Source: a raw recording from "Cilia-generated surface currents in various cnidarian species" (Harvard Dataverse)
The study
The authors apply a concentrated suspension of fluorescent beads to live cnidarians of many groups (corals, anemones, octocorals, hydrozoans, scyphozoans and others) and film them to trace any water movement along the body surface. There are usually three specimens or colonies per species, with no recorded treatments or controls.

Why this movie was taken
It is one of three recordings of the scyphozoan Cassiopea andromeda (specimen 3), probably the small polyp rather than the medusa (inferred). Orientation is unknown. Beads of 1-5 µm are the bright dots, clumps or clouds, and discs when out of focus; when they were added is not recorded. Cilia are not labelled, and no tissue stain is recorded; tints depend on the lighting. This is single-view colour video under red fluorescence lighting; the round black border is the edge of the optics. The excerpt covers 57 to 77 s of a 167 s video: 300 frames, 0.0667 s apart, one in two kept, shrunk 2.25x and cropped. Scale about 0.97 µm/pixel (inferred; whether before or after shrinking is not stated). Beads may also move by sinking, leftover flow or the animal's movements, and may stick in mucus; whole-view shifts and focus or brightness changes can come from the camera or operator.

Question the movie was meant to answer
Do beads move relative to the animal's surface, and if so where, in what direction and how fast?

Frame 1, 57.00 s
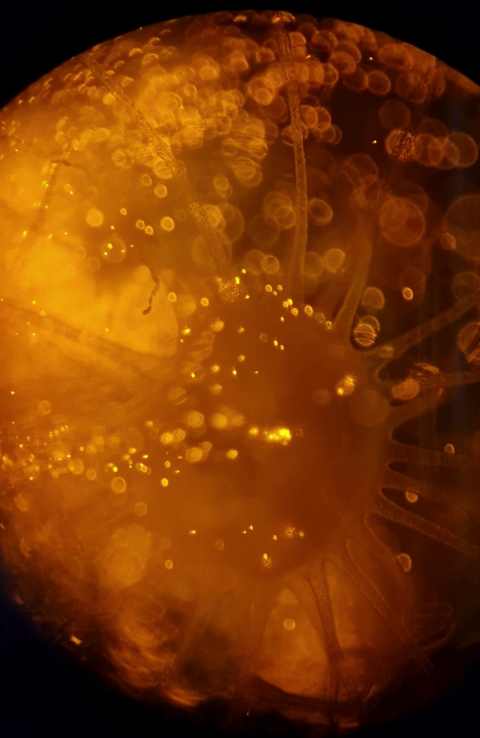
This is probably a Cassiopea scyphistoma, the small polyp stage, with slender tentacles radiating from the rim of a broad body that is most likely the oral disc, viewed roughly face-on. The body wall has two epithelia, epidermis and gastrodermis, separated by mesoglea. In scyphozoan polyps generally, a mouth opens at the centre of the disc, and the tentacles are solid, stiffened by a core of vacuolated gastrodermal cells and armed with nematocytes. Epitheliomuscular cells shorten the tentacles, while epidermal cilia can drive water and mucus over the surface, bringing in food, clearing debris and renewing the water layer through which gases exchange. The beads test whether such transport occurs here and which way it runs.

The polyp is relaxed: its tentacles are long and well separated, and their fine granular texture could be nematocyte clusters or the cellular core. Sharp beads lie over the disc and along its margin near the tentacle bases, so some are probably close to the epidermis, and a bright clump over the disc may be held in mucus. The large discs around the tentacles are out-of-focus beads in water at other depths. One frame cannot show whether any of them are moving, and the mouth cannot be identified with confidence.

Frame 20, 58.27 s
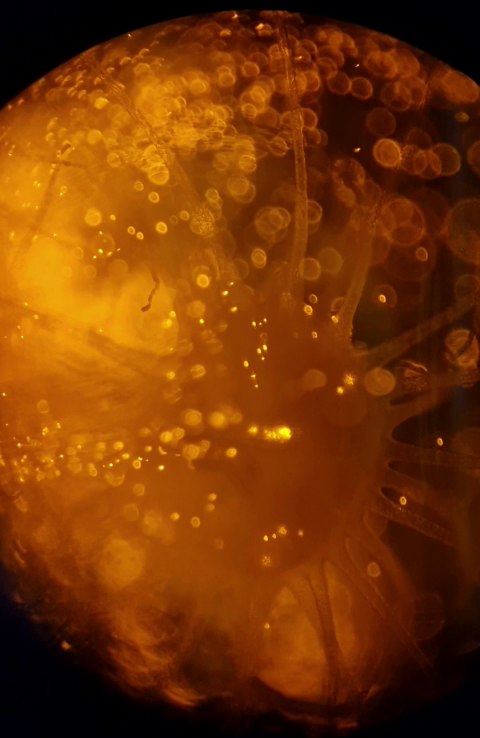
The polyp is moving water inward over its oral disc, most likely with epidermal cilia, and already letting it out over one side. Sharp beads that sat near the tentacle bases have travelled steadily onto the disc, while beads from the opposite margin move inward to meet them. Both paths bend the same way as they near the middle, and beads already on that side leave the disc past the tentacles there at 25-35 µm/s. The faster incoming beads cover about 50 µm/s, or roughly 110 µm/s if the scale applies to the unshrunk video.

Over the same interval the body outline and most tentacles hold position, so neither muscle contraction nor a whole-view shift explains the transport. Sinking or one uniform leftover current would not bring beads in from opposite sides, although leftover drift, which runs toward the outflow side, may help choose the exit. The bright central clump stays put while others move, supporting the idea that it is stuck, probably in mucus. Convergent flow would suit delivery of particles to a central mouth, but the mouth is unresolved and no bead is seen entering it.

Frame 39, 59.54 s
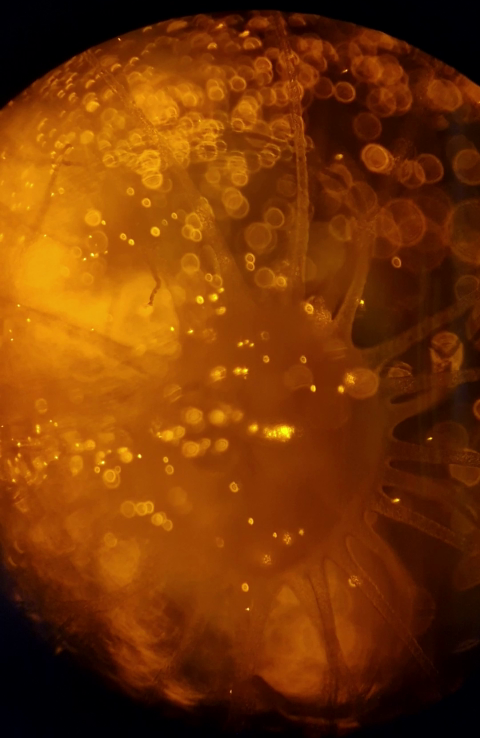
The polyp keeps drawing water in from its margin, but the stream turns as it crosses the disc and heads out over a neighbouring stretch of rim. One bead leaves a tentacle base and runs inward at roughly 70 µm/s (about 160 if the scale applies to the unshrunk video), and others approach from outside the tentacles more slowly. The leading beads of the earlier group stop short of the central clump, slide sideways at about 30 µm/s and blur as they move outward. They have changed depth, either lifting off the epidermis or sinking, and these frames cannot separate the two.

This refines my earlier picture of simple convergence on the middle: water enters over most of the rim, meets, and leaves over one side. A blurred bead beside that exit moves inward while others pass outward, so flow there also differs with depth. The central clump and several margin beads remain fixed, so adhesion, probably in mucus, coexists with flow. Most tentacles barely move, which still favours cilia over muscle.

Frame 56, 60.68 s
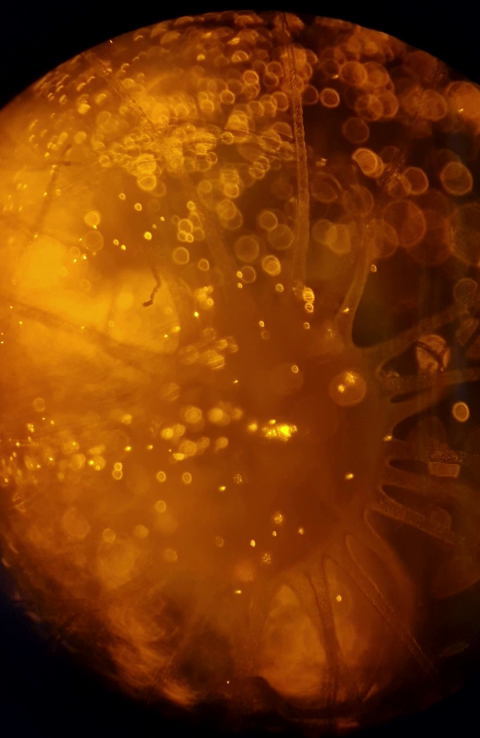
The polyp carries a bead right past its central clump without catching it. The bead enters from a tentacle base, runs inward at 55-80 µm/s (roughly 125-180 if the scale applies to the unshrunk video), reaches the clump's edge, then turns and slides along it until it lies over the clump's far end, still moving. The clump therefore does not hold everything that reaches it; either its mucus is covered or the bead travels above it. Other beads enter from neighbouring gaps and from tentacle bases elsewhere at about 35-45 µm/s, and the tentacles hold position, as expected if epidermal cilia drive a sustained flow. The inflow is uneven: one bead outside the disc slips past the tentacle bases instead of turning inward.

The earlier blurred stream keeps moving outward across the exit side of the rim. Near another margin, a speckled bead has now swung toward the rim twice, sharpening each time, and turned back. Its broken image suggests it is seen through tissue, so it probably circulates inside or behind the body. No bead is seen entering a mouth.

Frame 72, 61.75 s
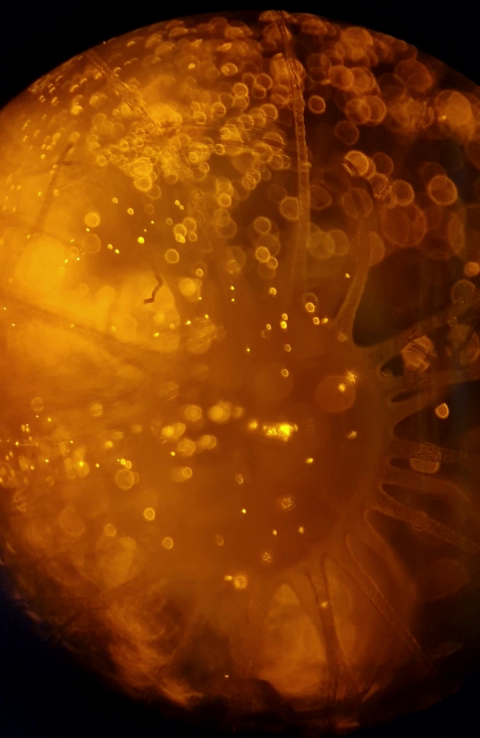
The polyp keeps pulling water from its margin onto the oral disc, and the bead that slid along the central clump leaves its far end at about 50 µm/s and blurs, so it was never captured. Two neighbouring beads at a tentacle base show that holding and transport occur side by side. One stays fixed throughout; beside it, a small cluster barely moves at first, then sharpens, separates and slides onto the disc at about 35 µm/s. Perhaps mucus had briefly held the cluster, or it came from slower water into the faster layer near the cilia.

Elsewhere on the rim, beads move inward at about 30-40 µm/s (70-90 if the scale applies to the unshrunk video). A blurred bead beside the exit side moves in faster, at about 60, rising in focus as it nears the meeting line, while another close by goes out at about 40. Water thus both enters and leaves there, probably at different depths. Out-of-focus beads beyond the tentacles creep inward more slowly, though leftover flow could contribute. The tentacles show no contraction, and no bead visibly enters a mouth.

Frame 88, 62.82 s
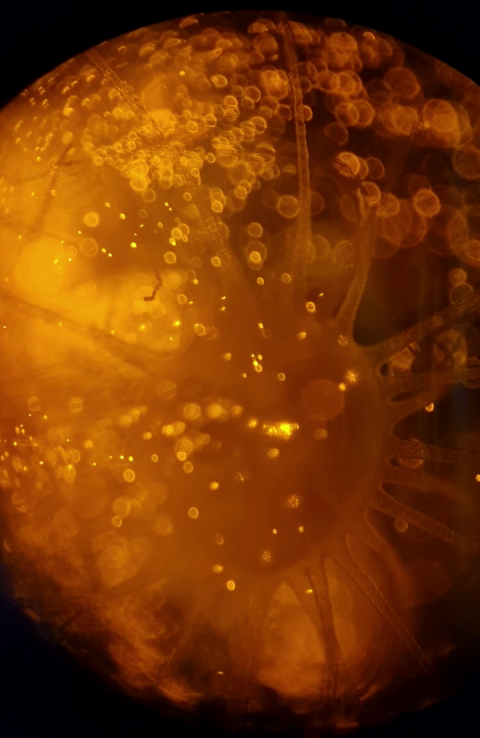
The polyp keeps moving water inward across its oral disc, and the tentacle-base stream noted earlier now narrows. A loose group of beads advances at about 45 µm/s, one of them nearer 70 (100-155 if the scale applies to the unshrunk video), and bunches as it goes, while a bead in or near its path barely moves. Neighbours entering between tentacles run slower, around 30-35 µm/s, perhaps because they lie at other depths: flow driven by epidermal cilia varies steeply with height above the surface.

The group heads to one side of the still-fixed central clump, not straight at it, so the clump probably marks adhesion rather than the mouth. Beads from other parts of the rim pass near it and continue toward the exit side. There, one blurred bead comes in at about 60 µm/s and sharpens, while beads just beyond the meeting line leave over the rim at about 45. Inflow and outflow are therefore neighbours at the same part of the margin. No tentacle shortens in a coordinated way, and no bead visibly enters a mouth.

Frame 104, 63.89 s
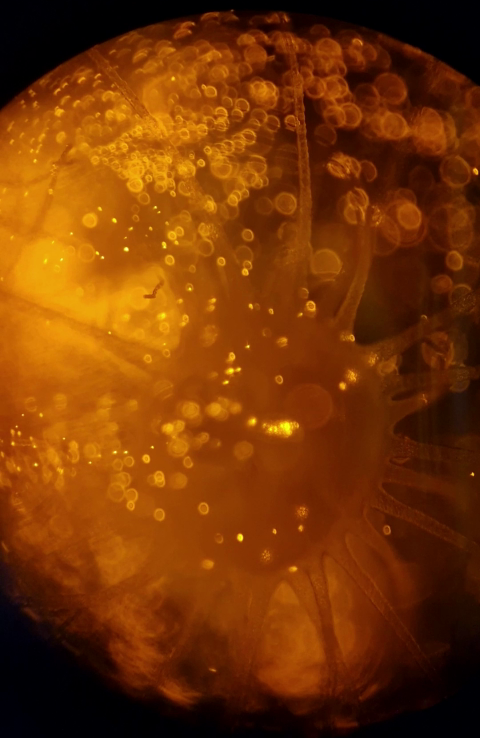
The polyp is still drawing water onto its disc, and the group that entered from the tentacle bases has now turned. Instead of continuing inward, its beads spread sideways short of the fixed central clump at roughly 30 µm/s (about 65 if the scale applies to the unshrunk video), toward the exit side. Near the clump, another bead slides the same way and blurs as it goes. This second turn resembles the earlier one, so the polyp probably maintains a standing flow pattern: streams from most of the rim meet, turn and leave together over one side, where beads go out at about 30-45 µm/s.

From the opposite margin, one bead sharpens and runs inward at about 45 µm/s. Close by, the speckled bead that has been circling there drifts back toward the rim at about 12 µm/s. Because tissue seems to overlie it, its motion probably belongs to fluid inside or behind the body, not to a return current over the disc. Farther out, a blurred bead crosses a tentacle without being held, most likely above or below it. The tentacles stay extended, and no bead visibly enters a mouth.

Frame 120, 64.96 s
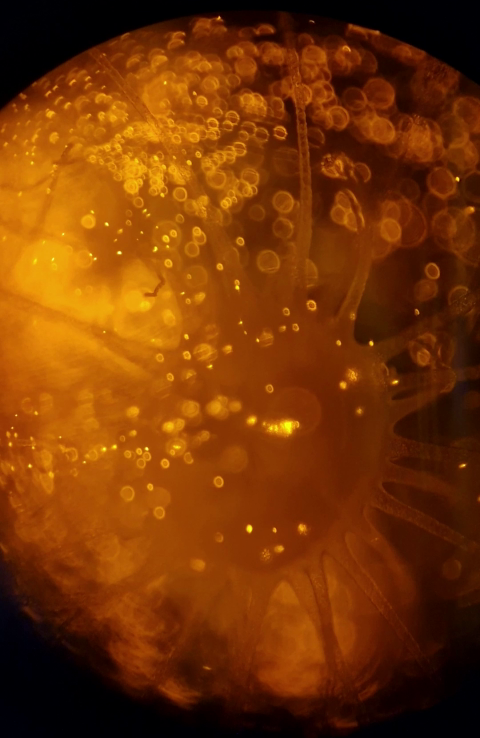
The polyp keeps its inflow running, and a tentacle base again shows that holding and transport coexist. One bead there stays fixed, as before. From behind it, another slides onto the disc at about 25-30 µm/s (65 if the scale applies to the unshrunk video), and a third emerges from beside the fixed bead and leaves faster. The third may have been freed from mucus or simply have passed at another depth, and the difference in pace could reflect height above the cilia.

The group that had turned short of the central clump moves on toward the exit side and blurs, so the stream again leaves the focal plane once deflected. A blurred bead arriving beside the exit now slows and sharpens where the streams meet.

Two speckled beads seen through tissue move outward toward different parts of the rim. The familiar one creeps, sharpening as it nears the margin; the other, facing the clump, travels at about 35 µm/s and also sharpens. Their fluid probably lies inside or behind the body, and runs against the inflow over it. No bead visibly enters a mouth.

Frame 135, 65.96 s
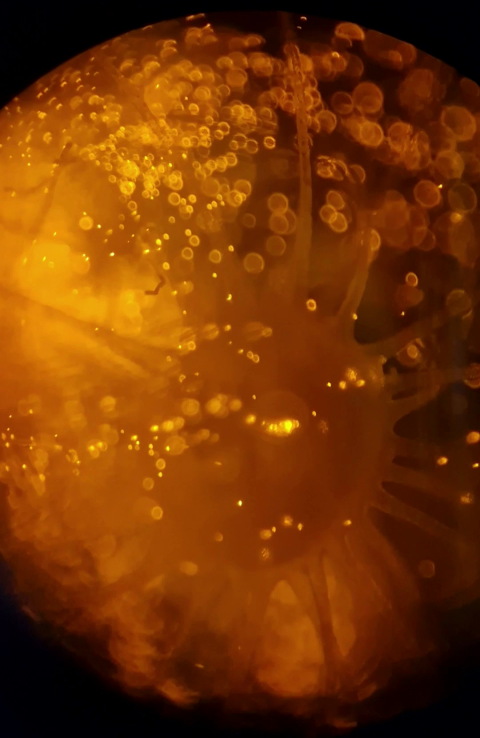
The polyp turns a bead around just inside its rim, probably within a circulation that lies under tissue. The speckled bead that had moved outward to the margin facing the central clump sharpens, reverses and runs inward at about 75 µm/s (roughly 170 if the scale applies to the unshrunk video). It then slows and breaks into speckles again. Near another margin, the first speckled bead also sharpens, turns and heads back. Two beads reversing inside the body outline, and blurring into speckles each time they move away from the rim, fit fluid turning over in the gastrovascular cavity, perhaps driven by gastrodermal cilia. An eddy behind the translucent body remains possible.

Over the disc, other beads enter from several sectors: two from tentacle bases at about 60-70 µm/s, another at about 50, and a slower one from the opposite side. The bead beside one starting point never moves, so it is probably stuck.

Outside the disc, distorted discs become round as they drift off a tentacle's edge; they had been seen through its tissue and are passing it, not caught. The tentacles stay extended, and no bead visibly enters a mouth.

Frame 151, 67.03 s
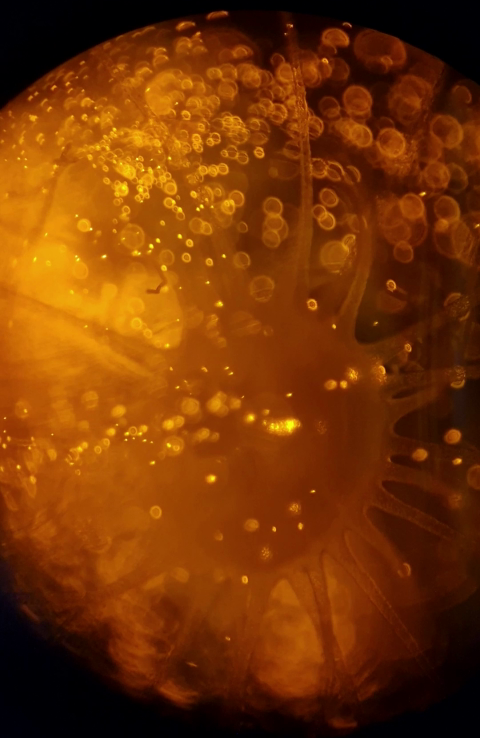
The polyp keeps drawing water across its disc, and a bead now picks up speed as it crosses the margin. It creeps beside the tentacle bases, then runs inward at about 60 µm/s (roughly 140 if the scale applies to the unshrunk video). It probably moved from slower water into the layer driven by epidermal cilia, or the cilia drive faster flow over the disc.

Ahead, another bead reaches the still-fixed central clump, slides along it without being caught and loses focus at about 40-50 µm/s, again changing depth. From another sector, a bead heads toward the clump at about 40 µm/s, and the pair that entered earlier turns aside. On the exit side, several beads leave over the rim at about 30-35.

Near the opposite margin, the circling speckled bead moves back inward at about 15 µm/s while a neighbour stays fixed, so it is free, not attached, and has again turned short of the rim.

Outside, a bead crosses a tentacle uncaught, distorted while seen through its tissue. Some tentacles sharpen, from slight bending or refocusing, but none shortens. No bead visibly enters a mouth.

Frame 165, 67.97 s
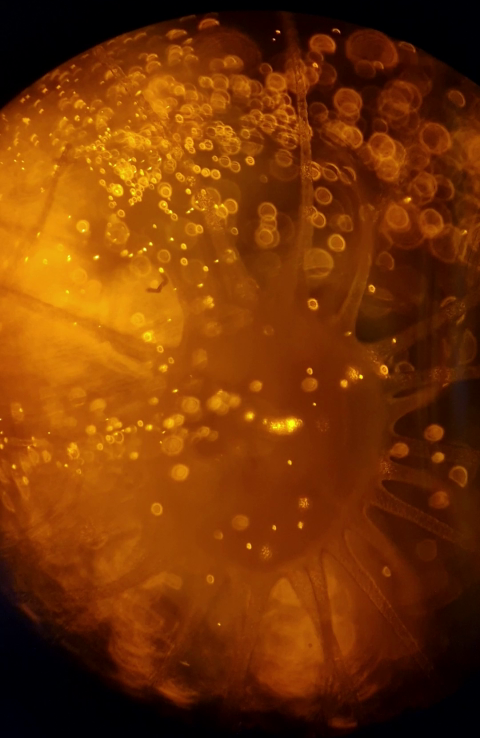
The polyp is still drawing water onto its disc from several sides at once. From a tentacle base, one bead runs inward at about 60 µm/s (135 if the scale applies to the unshrunk video), while two from other parts of the margin advance at about 35-40 µm/s (80-90 unshrunk). Beads between and beyond the tentacles approach at only 10-25 µm/s, consistent with epidermal cilia drawing slower outer water into a faster stream over the disc.

Past the fixed central clump, deflected beads carry on toward the exit side, one at about 50 µm/s, and spread out of focus with little loss of speed. Others cross the rim there at 30-40 and then slow among the tentacles. The outflow is therefore a broad stream leaving the disc; this interval shows no bead coming back from it onto the disc.

Near the opposite margin, the circling speckled bead now drifts sideways, roughly parallel to the rim, while nearby beads stay fixed. The tentacles show no contraction, and no bead visibly enters a mouth.

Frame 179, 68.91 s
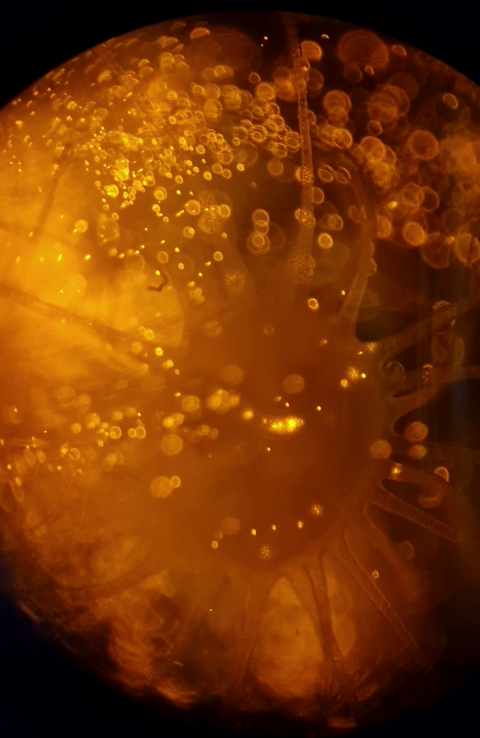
The polyp is running inflow and return flow at different depths over the same patch of disc. A fairly sharp bead travels inward at about 40 µm/s (90 if the scale applies to the unshrunk video), while a blurred one goes outward at about 25; they overlap and pass. The outward bead is one that had entered over a nearby margin seconds before, run inward, blurred and swung round, so some of the inflow does bend back toward the rim beside the exit. Other beads cross the exit margin at about 35-40.

Another bead slips past a tentacle, breaks into speckles while seen through it, then emerges sharp and speeds up toward the disc. It was not captured. Vacuolated core cells probably act as tiny lenses, since another tentacle gives a large blurred bead a similar texture. This supports reading the speckled bead that circles near the margin as a single particle beneath tissue, inside or behind the body.

Elsewhere, a bead leaves a tentacle base at about 65 µm/s. The central clump stays fixed, no tentacle shortens, and no bead visibly enters a mouth.

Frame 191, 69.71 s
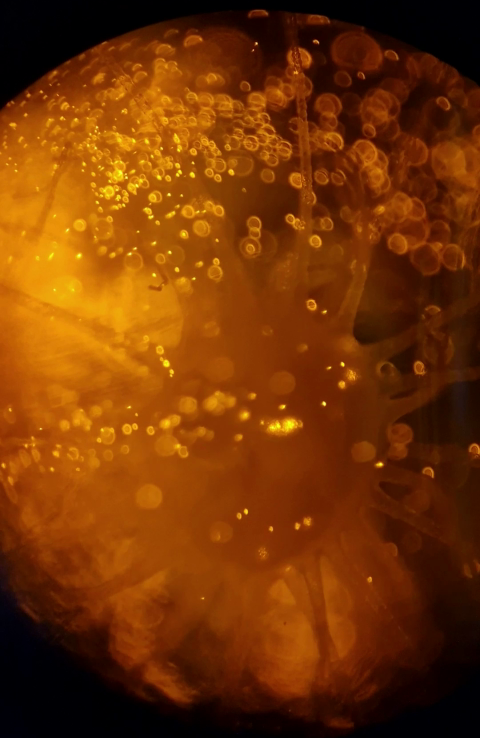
The polyp's inflow speeds up as it crosses the margin, now at two neighbouring sites. Two beads linger at tentacle bases, speckled where tissue probably overlies them, then emerge sharp. One runs onto the disc at up to about 80 µm/s (180 if the scale applies to the unshrunk video), among the fastest seen; the other at about 45. This strengthens the idea that water passes from a slow outer region into a fast layer driven by epidermal cilia, although a change in height could give the same acceleration.

Another bead slips past the fixed margin cluster at about 60 µm/s without being held, so adhesion there catches only some particles. A smaller one passes a nearly still neighbour at about 40. On the opposite side, a sharp bead moves inward as a large blurred disc beside it drifts outward at about 25 and spreads, again fitting layered flow.

Several tentacles lose sharpness as the whole view jolts by a few micrometres, but none shortens. No bead visibly enters a mouth.

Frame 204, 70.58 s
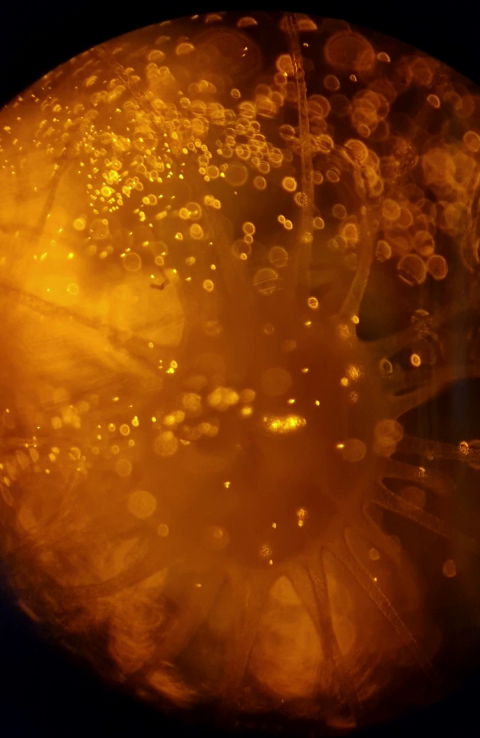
The polyp keeps drawing water inward from several parts of its rim. A close pair of beads crosses the disc from one margin at about 35 µm/s, while a bead enters from a neighbouring sector and another passes the fixed margin cluster, both at about 50 (115 if the scale applies to the unshrunk video). Attached beads and the body shift only slightly, so the transport is real relative to the epidermis and still fits ciliary driving.

Under the tissue facing the central clump, the speckled bead that had turned back from this stretch of rim is moving outward toward it again. It never left the spot in between, so it is the same particle retracing its path.

Beyond the rim, two speckled patches become smooth discs as they slide past a tentacle base, supporting the idea that overlying tissue breaks up the image of a single bead. Many blurred beads, both outside and over the disc, drift the same way at about 10 µm/s, so my earlier reading of the slow outer approach as ciliary suction may partly reflect leftover flow. No tentacle shortens, and no bead visibly enters a mouth.

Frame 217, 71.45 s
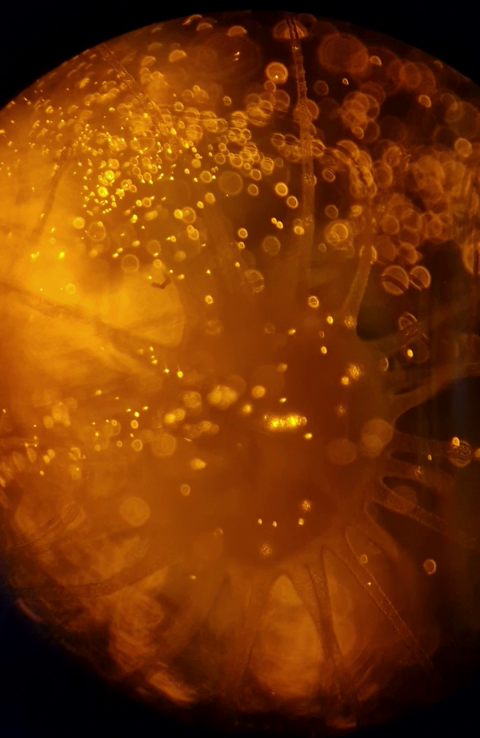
The polyp closes a circulation loop beneath its rim. The speckled bead facing the central clump reaches the margin, sharpens, turns and heads inward at about 45 µm/s, about 6 s after it last turned there. A repeated closed path confined within the body outline probably lies in the gastrovascular cavity; in black corals, cilia there drive two-way flow at up to 300 µm/s [PMC13319206]. An eddy behind the body is not excluded.

Over the disc, inflow holds up against the background drift. From one margin, a blurred bead runs inward at about 50 µm/s (115 if the scale applies to the unshrunk video), roughly opposite to the 10-25 µm/s drift of out-of-focus beads elsewhere. Leftover flow cannot account for this, which strengthens the case for epidermal cilia.

At a tentacle base, beads use the same route in succession: one crosses the margin at about 60 µm/s, and another sharpens as it emerges behind it. A neighbour stays fixed, probably stuck. Elsewhere beads enter at 35-45, and one moves sideways of the clump at about 40 and blurs. No tentacle shortens, and no bead visibly enters a mouth.

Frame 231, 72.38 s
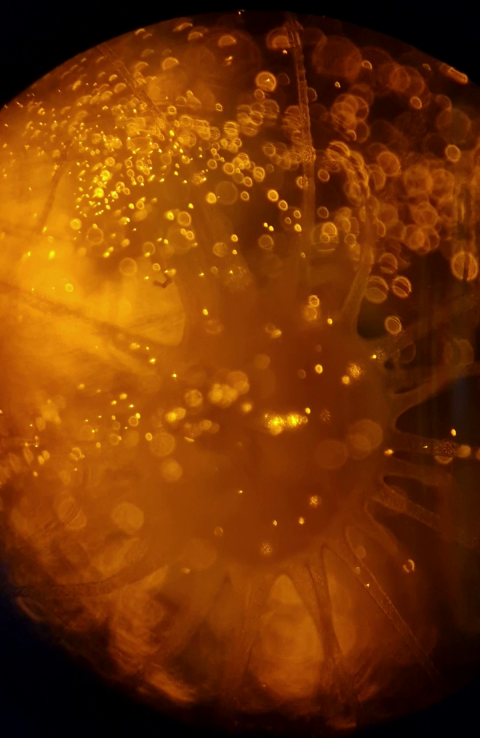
The polyp keeps feeding beads onto its disc along the same routes, and the most direct stream again turns beside the fixed central clump. One bead runs from the margin to the clump's edge at 65-80 µm/s (about 145-180 if the scale applies to the unshrunk video), while beads ahead slide sideways past it at about 40. They reach the clump without being caught, so adhesion there is probably selective or confined to another depth.

Behind the fast bead, another follows at about 50 µm/s from beside a tentacle base. A speckled bead there then swings around the tentacle and sharpens before entering. Such repeated use suggests that epidermal cilia drive a stable local path. Next to it, a large blurred bead rises into focus from the disc side, moving outward toward the bead that has been held at this base since the start of the excerpt.

Inflow at about 35-40 µm/s also comes from between tentacles and from another part of the margin, where two neighbours stay fixed and the circling speckled bead drifts sideways under the tissue. No tentacle shortens, and no bead visibly enters a mouth.

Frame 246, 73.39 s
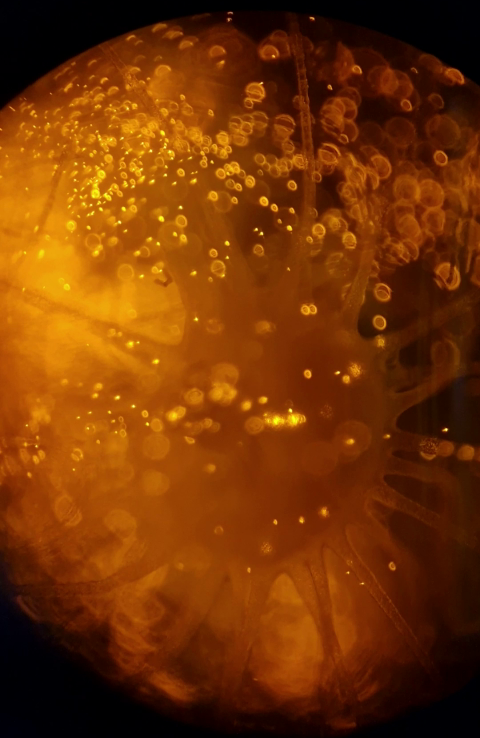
The polyp loosens a bead that had been held at a tentacle base since the start of the excerpt, more than 15 s. The blurred bead approaching from the disc side comes into focus, overlaps it, and the two end side by side, displaced several micrometres toward the disc. The close pair is thus one long-held bead and one newcomer. Perhaps the newcomer stuck in the same mucus and the flow then pulled on both; two beads at slightly different depths could also look paired. From beside them, another bead runs inward at about 55-60 µm/s (130 if the scale applies to the unshrunk video), the contrast expected between held and free particles.

Farther in, one bead slides sideways along the fixed central clump at about 45 µm/s while the next reaches its edge, so successive beads turn at the same place and go on toward the exit side.

On another margin, the circling speckled bead swings toward the rim and sharpens while two neighbours stay fixed. This supports the idea that tissue distorts its image and that it moves beneath the surface. No tentacle shortens, and no bead visibly enters a mouth.

